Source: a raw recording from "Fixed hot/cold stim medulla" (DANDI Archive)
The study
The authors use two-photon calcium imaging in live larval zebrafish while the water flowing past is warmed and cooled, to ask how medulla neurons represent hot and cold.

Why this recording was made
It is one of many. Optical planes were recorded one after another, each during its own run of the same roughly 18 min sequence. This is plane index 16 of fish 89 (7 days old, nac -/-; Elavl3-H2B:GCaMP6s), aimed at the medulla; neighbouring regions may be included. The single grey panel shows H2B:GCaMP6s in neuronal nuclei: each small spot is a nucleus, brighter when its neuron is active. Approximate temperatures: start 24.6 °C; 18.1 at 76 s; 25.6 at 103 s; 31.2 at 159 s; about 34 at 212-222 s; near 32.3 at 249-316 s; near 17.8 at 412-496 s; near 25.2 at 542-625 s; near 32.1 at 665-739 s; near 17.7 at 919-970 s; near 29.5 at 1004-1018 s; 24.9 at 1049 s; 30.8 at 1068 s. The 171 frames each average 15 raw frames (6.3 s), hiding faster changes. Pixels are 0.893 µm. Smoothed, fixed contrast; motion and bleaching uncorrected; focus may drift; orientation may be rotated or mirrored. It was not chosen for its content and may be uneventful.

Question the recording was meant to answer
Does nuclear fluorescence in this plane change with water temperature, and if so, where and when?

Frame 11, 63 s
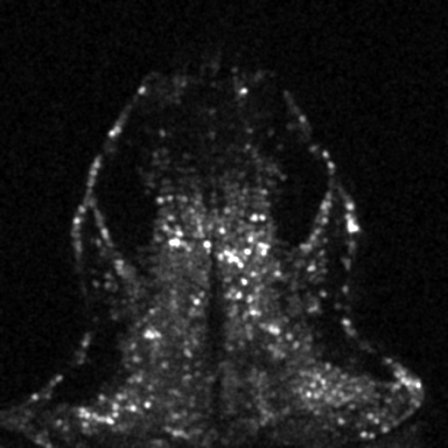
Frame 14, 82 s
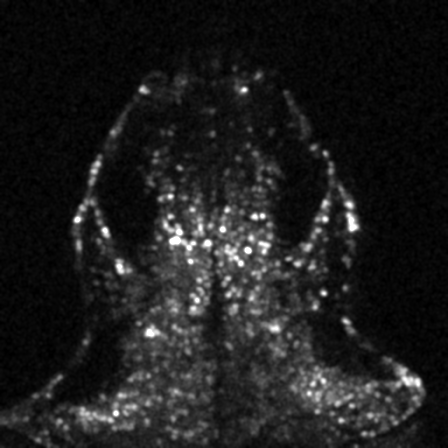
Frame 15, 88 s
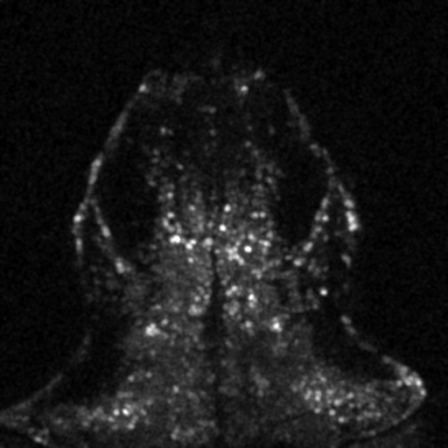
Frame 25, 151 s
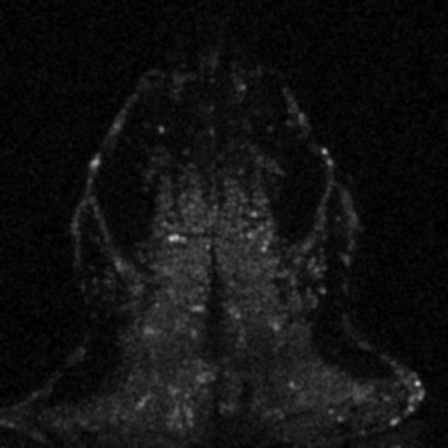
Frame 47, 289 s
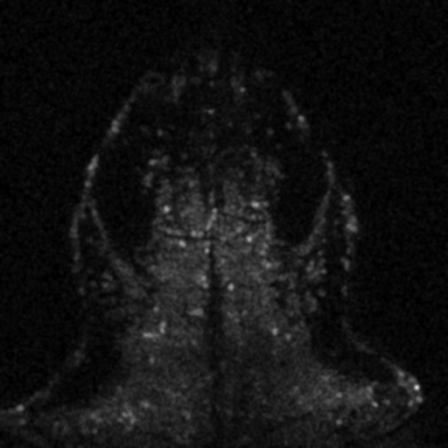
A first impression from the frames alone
The two sides of the medulla seem to join the cold response in the same order each time: one paramedian side first, the other later. Seen: at 57-63, 390-396 and 911 s, the dense early cluster lies on the same side of the midline while the opposite side is sparse. The opposite paramedian column stands out only at 82 s, 408-427 s and 930-942 s, and in the later two coolings it peaks around or after the arrival at steady cold. The notes read the first case as plane tilt and later mention the column, but never treat the order as a pattern repeated across three coolings of different speed. Inference: this could be a lateralised delay, for example from unequal cooling of the two sides by the flow, different thresholds, or one side driving the other. A tilted plane moving reproducibly in depth with temperature would look similar.

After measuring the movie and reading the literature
No reliable left-right lag in cold response
When the water cools, somewhat more nuclei on one side of this fish's hindbrain become bright early, but the typical rise time of the two sides differs by less than one 6.3 s frame and mirror-matched nuclei show no preferred side, so a dependable left-right lag was not established.

When water around this larva cools, nuclei across the hindbrain brighten strongly. The question is whether one side of the midline always joins first. Adjacent planes, 3D motion correction, reversed flow and unaveraged frames were unavailable, so tilt and short lags could not be tested.

What prompted the question is partly real. At 63 s, 18 of 44 paramedian nuclei on image right had passed a fixed brightness, against 6 of 35 on image left (p=0.028). At 390 s the bias is weaker (18/44 vs 8/35, p=0.10) and at 911 s it is absent (22/44 vs 17/35).

A side-wide lag is found in 0 of 3 coolings. Scaling each nucleus to its own rise, left follows right by 2.1, 0.1 and 3.0 s, all intervals spanning zero, with frames of 6.3 s. In mirror-matched pairs the differences are -0.4, 0.5 and 1.9 s; right leads in all three coolings in 9 of 29 pairs and left in 8 of 29. The limit matters: an imposed one-frame delay is detected in three of three coolings on the left but two of three on the right, and half a frame is mostly missed.

Some results go against this reading. The earliest quarter of nuclei favours the right in all three coolings, by 6.9 s on average (permutation p=0.064), and counts scaled to each nucleus's maximum still lean right, not significantly. Larger right responses therefore do not explain everything, and the amplitude differences themselves are not significant.

What does repeat is the order of individual nuclei (rho 0.52-0.66), which side does not predict (p=0.37). Oblique or front-back splits differ more (6-7 s) than left-right (1.7 s). I infer that a reproducible early minority is unevenly sampled in this plane; chance or plane roll could do that, neither shown.

No other movie, 0 of 4, has a paramedian lag in every cooling. In two more planes of this fish the early quarter leans, if anything, the other way. Fish 94 has a whole-field right lead in three of three coolings, but its plane is asymmetric and brighter on the right, and the lead is patchy.

Processing could contribute: fifteen-frame averaging hides sub-frame timing, a single plane cannot separate depth from side, and fixed contrast clips 8-10% of nuclei.

The record is silent on side timing and the source paper was not found. The nearest opened work shows temperature modulating spontaneous left-right hindbrain alternation, not a fixed-side lag.

Conclusion: a weak early-count asymmetry in one plane of one fish. A dependable lateralised delay is not supported; one below about a frame, or limited to a small early subset, remains open.

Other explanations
1) Tilted plane sampling different depths: possible contributor, about 45%, can coexist with the best explanation; not proved. For: unequal left-right outline at y 320-400; fish 94, visibly asymmetric, has the largest side difference. Against: no direct test; the outline is also affected by yaw. Axial motion is not separable because image correlation with warm references falls on both sides and is confounded by activity; residual in-plane shifts of the two halves stay within about 0.4 px.
2) True lateralised early subset or delay (uneven cooling, one side driving the other): about 10%. For: early quarter right in 3 of 3 coolings, p=0.064; fish 94 early quarter 12.2, 1.5, 0.1 s, p=0.010, carried by cooling 1; fish 94 whole-field lead in 3 of 3 coolings. Against: mirror pairs split 9 to 8; z12 early quarter leans the other way (-3.5 s, p=0.37) and z2 too (-3.1 s, p=0.45); fish 92 -0.2 s, p=0.93. Fish 94 lead is patchy: caudal-midline block 11.2, 13.6, 4.6 s (p=0.0006, 0.024, 0.18), y 150-330 1.7, 5.1, 0.9 s, n.s..
3) Display clipping: minor; 8% of left and 10% of right nuclei near saturation; removing them brings the difference near zero. In fish 94 0% left and 15% right.
4) Side-specific temperature threshold across the whole population: needs a shift in half-rise; not seen above about a frame.

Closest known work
Nearest opened: PMC10171858 (passages read): recordings of the zebrafish anterior rhombencephalic turning region at 18-33 °C; temperature sets how long activity persists on the left or right. Same: larval hindbrain, temperature, left-right populations. Differs: spontaneous alternation, not a fixed-side lag in a cold response. What would be left as new is a fixed leading side during cooling, which is not established here.
PMC5608914 (passages read): hindbrain left-right oscillating population; a bilateral flash tends to evoke one side or the other. Differs: visual stimulus, side varies.
PMC8996001 (passages read): gradual cooling gives a calcium surge in pretectum and hindbrain. Same: broad brightening on cooling. Differs: anaesthesia; no side order in the passages read.
PMC4978520, PMC4841782 (abstracts only): left-right hindbrain circuits, no cooling.

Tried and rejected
Zone means and bright-pixel percentiles: show the impression but mix amplitude with time. Local-background subtraction: no paramedian difference. Caudal field y 330-448, |dx|<80, cooling 3: +11.1 s, p=0.017, one hit among 18 side comparisons per trace type; p=0.074 with background subtraction, absent in coolings 1-2. Quarter-rise without saturated nuclei: -1.2, +4.8, -1.9 s, n.s.. Amplitude as the full explanation: rejected, because own-maximum counts still lean right and amplitude differences are n.s.. Correlation with warm frames as a depth test: confounded by activity.

